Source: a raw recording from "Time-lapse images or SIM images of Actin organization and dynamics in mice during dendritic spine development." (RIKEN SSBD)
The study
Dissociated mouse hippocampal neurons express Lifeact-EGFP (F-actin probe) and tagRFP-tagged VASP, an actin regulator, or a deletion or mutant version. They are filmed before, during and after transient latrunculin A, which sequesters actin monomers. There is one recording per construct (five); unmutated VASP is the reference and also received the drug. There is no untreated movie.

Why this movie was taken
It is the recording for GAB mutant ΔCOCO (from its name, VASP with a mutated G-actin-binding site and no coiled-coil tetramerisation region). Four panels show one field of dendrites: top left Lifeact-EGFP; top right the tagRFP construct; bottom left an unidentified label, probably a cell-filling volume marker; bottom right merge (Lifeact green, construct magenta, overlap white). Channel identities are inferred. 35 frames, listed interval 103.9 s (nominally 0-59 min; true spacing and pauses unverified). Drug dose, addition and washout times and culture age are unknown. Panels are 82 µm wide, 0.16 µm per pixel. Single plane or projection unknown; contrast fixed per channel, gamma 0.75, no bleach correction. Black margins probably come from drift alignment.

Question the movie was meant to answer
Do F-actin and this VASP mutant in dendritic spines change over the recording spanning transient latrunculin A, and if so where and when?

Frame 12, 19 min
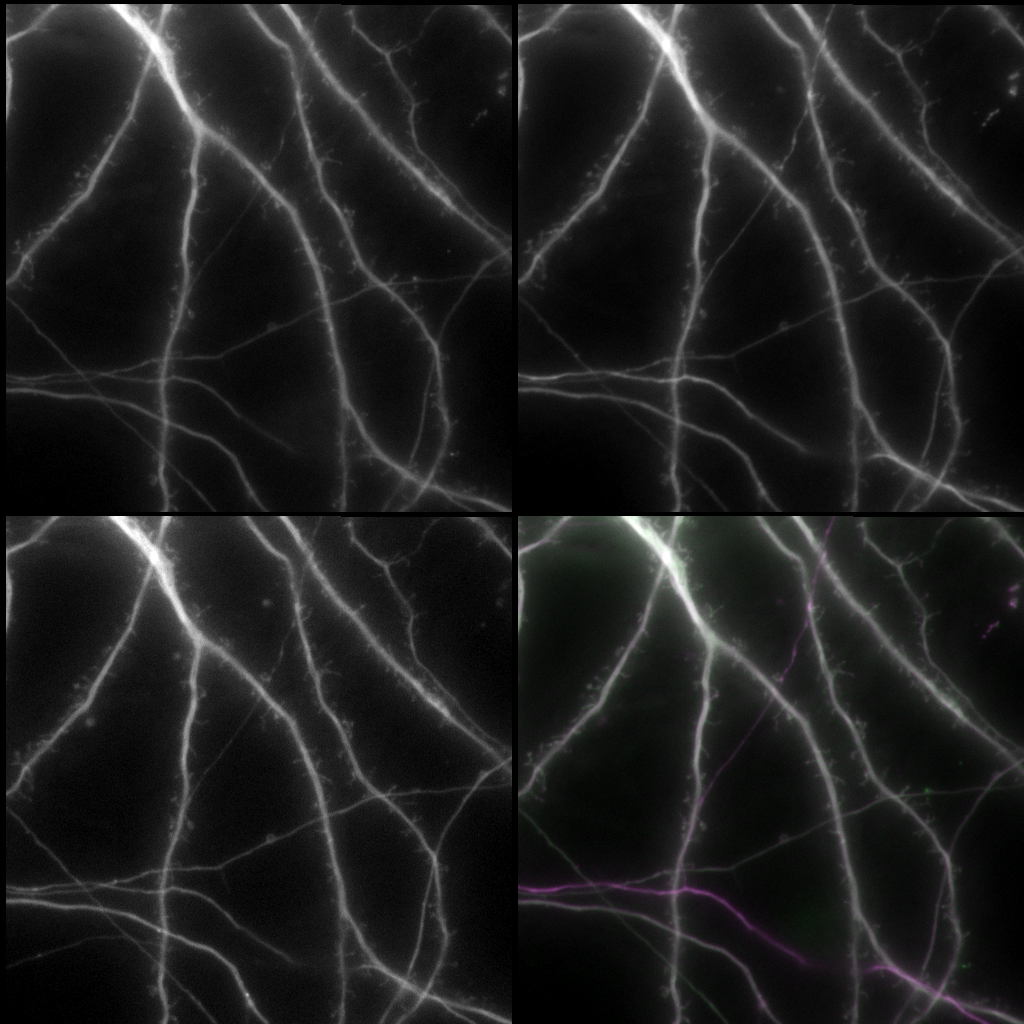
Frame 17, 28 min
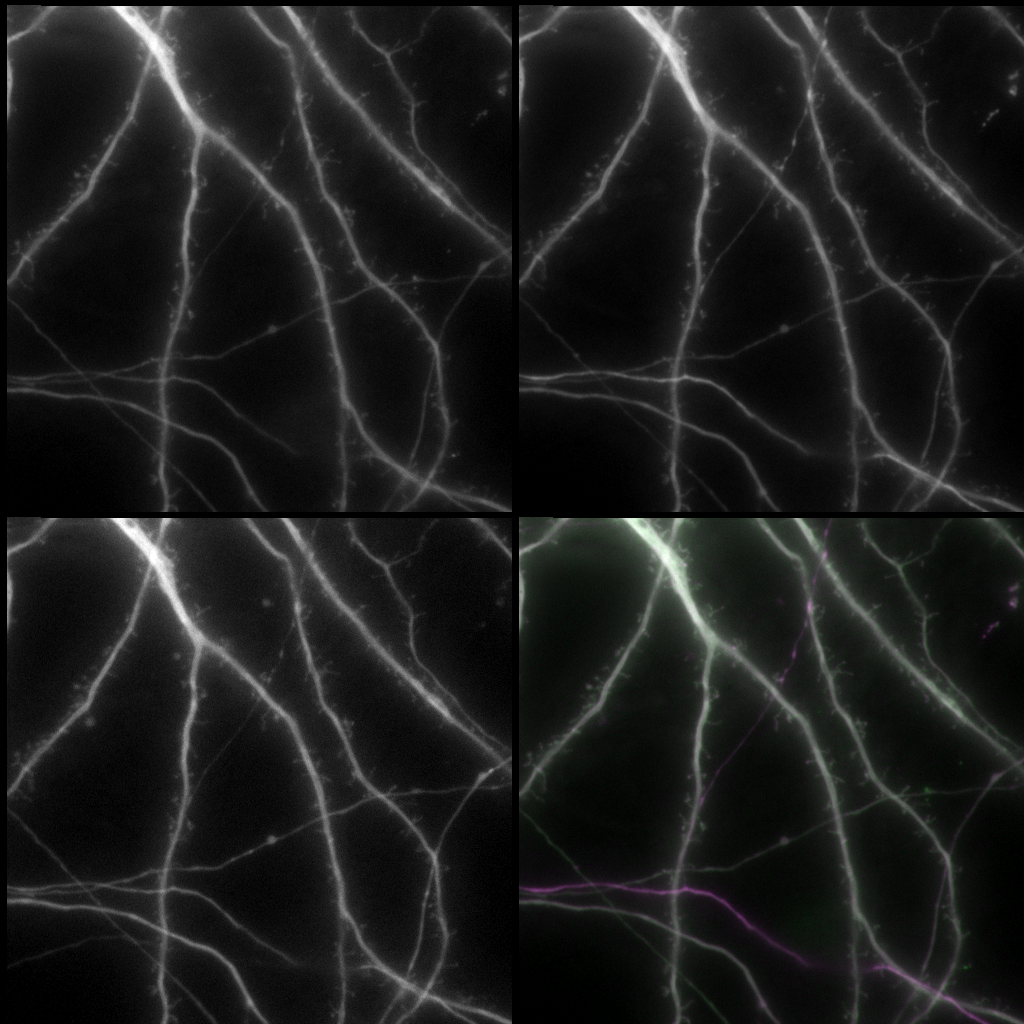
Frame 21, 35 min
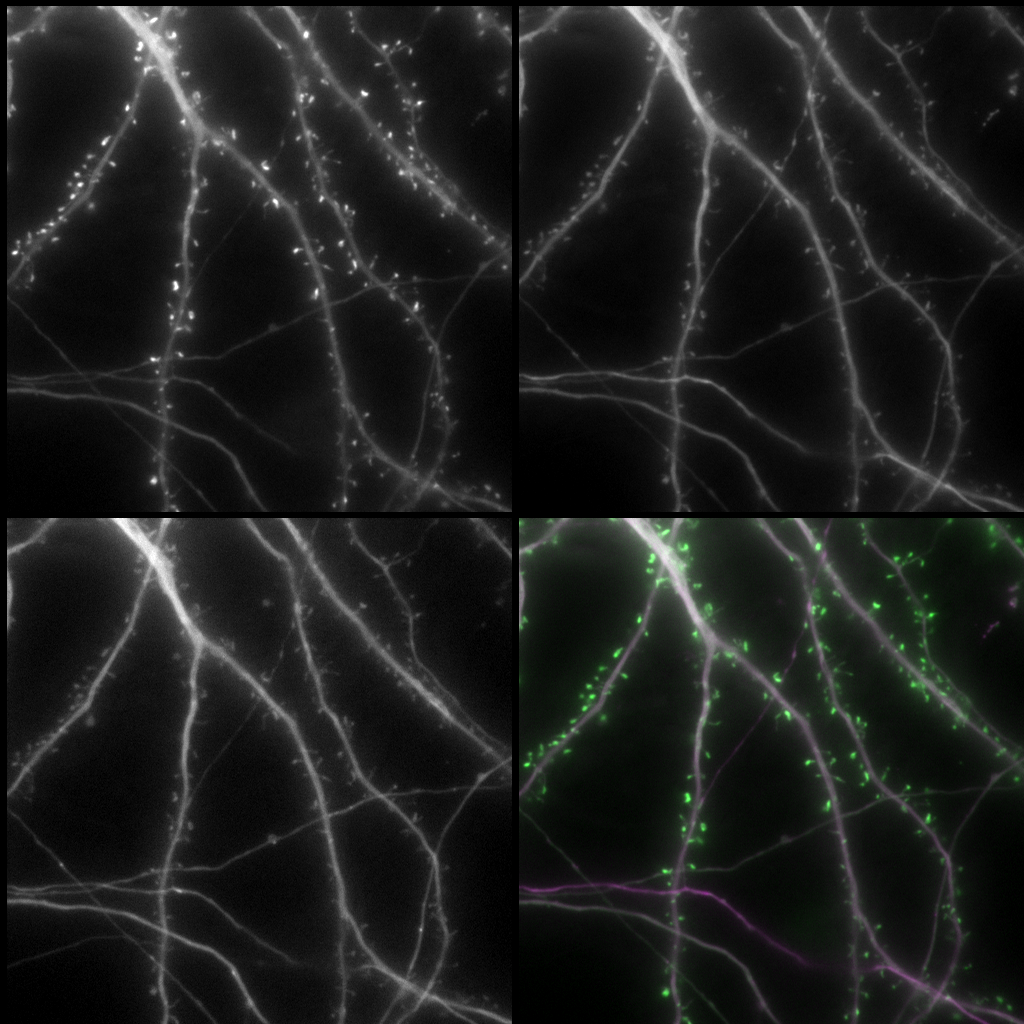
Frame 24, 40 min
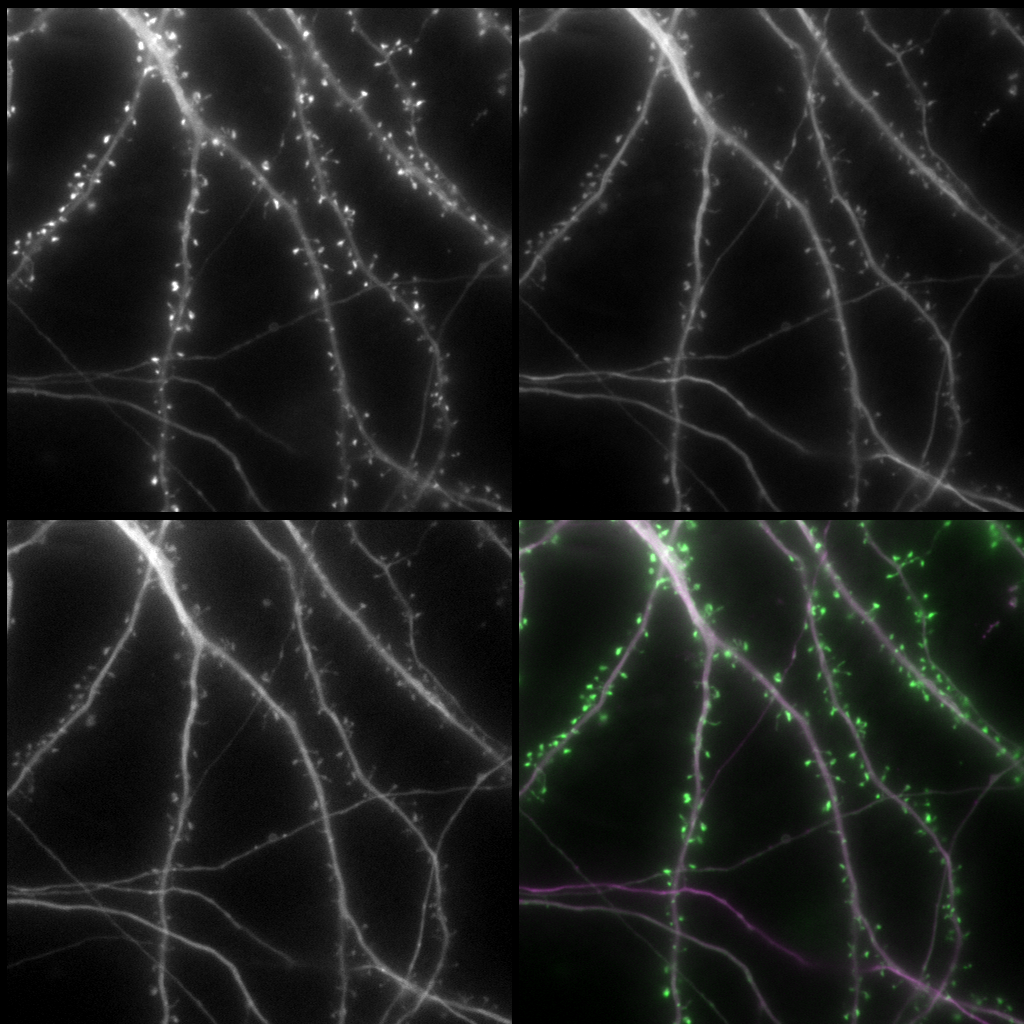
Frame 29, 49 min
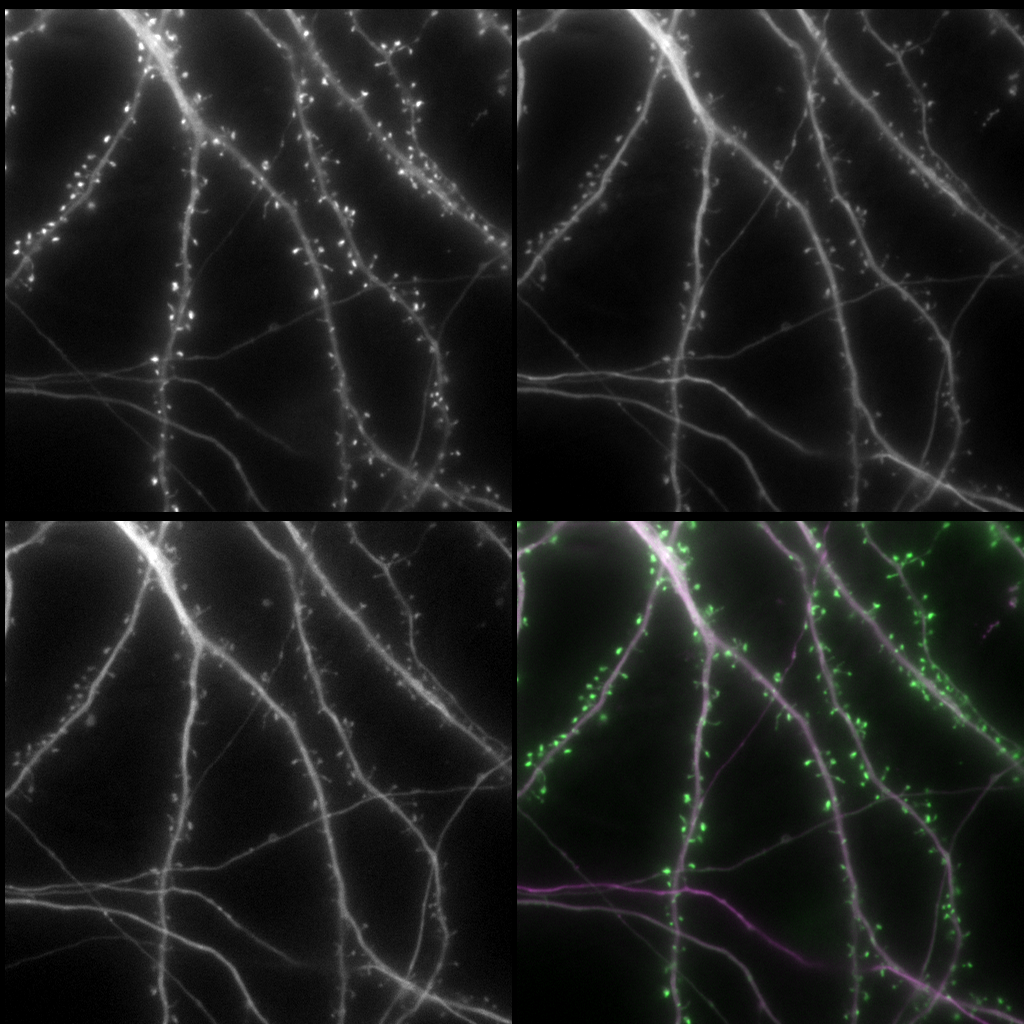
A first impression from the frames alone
Spine F-actin restarts as elongated or crescent-shaped patches, then fills into round heads. Seen: after many depleted frames, Lifeact returns within one interval (31 to 33 min). Several first patches look bar- or crescent-shaped, and by 35-40 min most are rounder. Known: in other work, spine monomers are added mainly near the membrane. Inference: latrunculin release synchronises many spines, so the first filaments may mark where the nucleating machinery survived. If the patches line the outline of the collapsed head, the head is rebuilt from its edge. A flattened head filling evenly would look similar at this resolution.

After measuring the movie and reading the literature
Spine actin first returns as narrow patches
When actin suddenly reappears in dendritic spines late in a recording with an actin-blocking drug, its first patches are slightly narrower than those about seven minutes later, and a few look like crescents, but the images cannot tell whether actin starts at the head's edge or fills a spine that has already changed shape.

The tests needed to interpret these patches are a membrane or synapse label, resolution below 0.3 um, and images seconds apart. None can be run on this file. The substitute, comparison with the volume-like channel just before restart, was run and is not decisive.

What is seen is a synchronous return of spine F-actin between frames 19 and 20 at about 122 sites, with negligible drift. In 105 patches followed, width rises from 0.54 to 0.63 um by frame 24 while length barely changes; aspect falls from 1.60 to 1.45. Both survive noise matching. Crescents are clear in 2 of the 16 brightest sites, but the concavity trend fails noise matching. The title's 'elongated' is a modest shift and 'crescent' a minority.

Could spines simply fill a shape left by actin loss? In 17 of 28 isolated spines the volume-like outline was most elongated just before restart; 9 of 14 elongated first patches align with that outline, and 7 of 14 have it elongated too. Against this, the elongation shrinks to 12 or 14 of 28 with other settings, outline width does not fall, and the patches match the outline after recovery better, 13 of 14. That later match could mean actin reshapes the head, or bleed-through, since channels rise together. I therefore favour filling of a deformed spine only at about 50%.

Edge-first rebuilding has little positive support: outward shifts are 0.04-0.11 um in this movie, below a pixel, and vanish in dEVH2. It is not excluded. A compact, off-centre restart fits the smaller extent of the first gain, but its movement test passes only in main, with one selection, and dEVH1.

The image processing matters. Each panel may be a single plane or projection, so a disc seen side-on looks like a bar. The 104 s interval merges fast growth. The half-maximum contour, smoothing and gamma removal affect widths near the optical limit; the noise control limits this but does not remove it. Selecting isolated spines kept 28 of 122 sites.

Narrow first patches recur in the four other movies, greater elongation in one. With one recording per construct and no untreated movie, nothing assigns this to the mutant; drug timing is inferred.

The source paper was not found (a check and searches). The nearest paper opened, PMC4514647, reports reversible spine narrowing at constant length after latrunculin. What remains new is small: the first returning F-actin is briefly narrower, cause untested.

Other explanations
1. Off-centre or sub-head restart, then spread, not necessarily at the membrane (about 25%, may coexist). For: gain is more compact than the pre-restart protrusion (major SD 0.26 v 0.32 um); early centroid movement exceeds later movement in main (0.113 v 0.089 um, p=0.02) and dEVH1 (0.164 v 0.085, p=0.001). Against: main is not significant with later-frame selection (p=0.18); absent in dEVH2 (p=0.55).
2. Edge-first rebuilding (about 10%). For: in main the first gain lies further outward than later gain, 0.107 um (n=29, p=1.2e-4). Against: 0.038 um with other selection (n=33); 0.03-0.04 in dEVH1, none or reversed in dEVH2; all below one pixel (0.16 um). No preferred angle to the outward axis in 24 patches (9, 7, 8 in 30-deg bins), though 10 of 14 more elongated ones are transverse. Some start at base, some at tip. Missing: membrane label and resolution, so not refuted.
3. New actin reshapes the head within the 104 s gap (about 10%). For: patches match the after outline best. Against/limit: all channels rise together at restart (dC/dL 0.147, r=0.84; dV/dL 0.236, r=0.95), so bleed-through of Lifeact could create this match.
4. Noise or optical blurring (about 5%). Width survives noise matching; the crescent trend does not. Blooming of brighter later patches is not fully excluded.

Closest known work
Nearest: PMC4514647 (passages opened): latrunculin B on cultured hippocampal neurons cut spine width 30%, recovering to 90% an hour after washout, with length unchanged. Same: reversible change in spine width at constant length. Differs: whole-spine shape at three time points, not the shape of the first returning F-actin. Left as new: only that first F-actin patches are narrower for a few minutes.
PMC3031527 (passages opened): latrunculin halves head diameter, length unchanged, and describes head 'deflation'; no washout in the passages read.
PMC2771285 (passages opened): single-molecule actin tracking; no drug recovery in the passages read.
PMC9998662 (passages opened): EVL drives membrane-directed polymerisation at dendritic filopodia tips; makes distal assembly plausible, different structure and no washout in the passages read.

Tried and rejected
My own earlier claim that heads were already flattened: weakened by window, threshold and width tests and by the better match to the after outline. Orientation match as a discriminator: first patches are 13.0 deg from the pre-restart outline, but also 15.9 deg from baseline and 14.3 from later actin. Patch aspect v volume aspect across spines: rho 0.01, p=0.94 in main; 0.10 dEVH1; 0.33 dEVH2. Correlation with the pre-restart volume channel higher at restart than later: not so in main (0.60 v 0.66, p=0.77) or dEVH1; slight in dEVH2. Same-frame Lifeact/volume ratio: unsafe because channels co-vary. Outward offset from pre-restart volume: discounted, volume includes neck. Raw solidity difference (p=1.4e-6) fails noise matching.

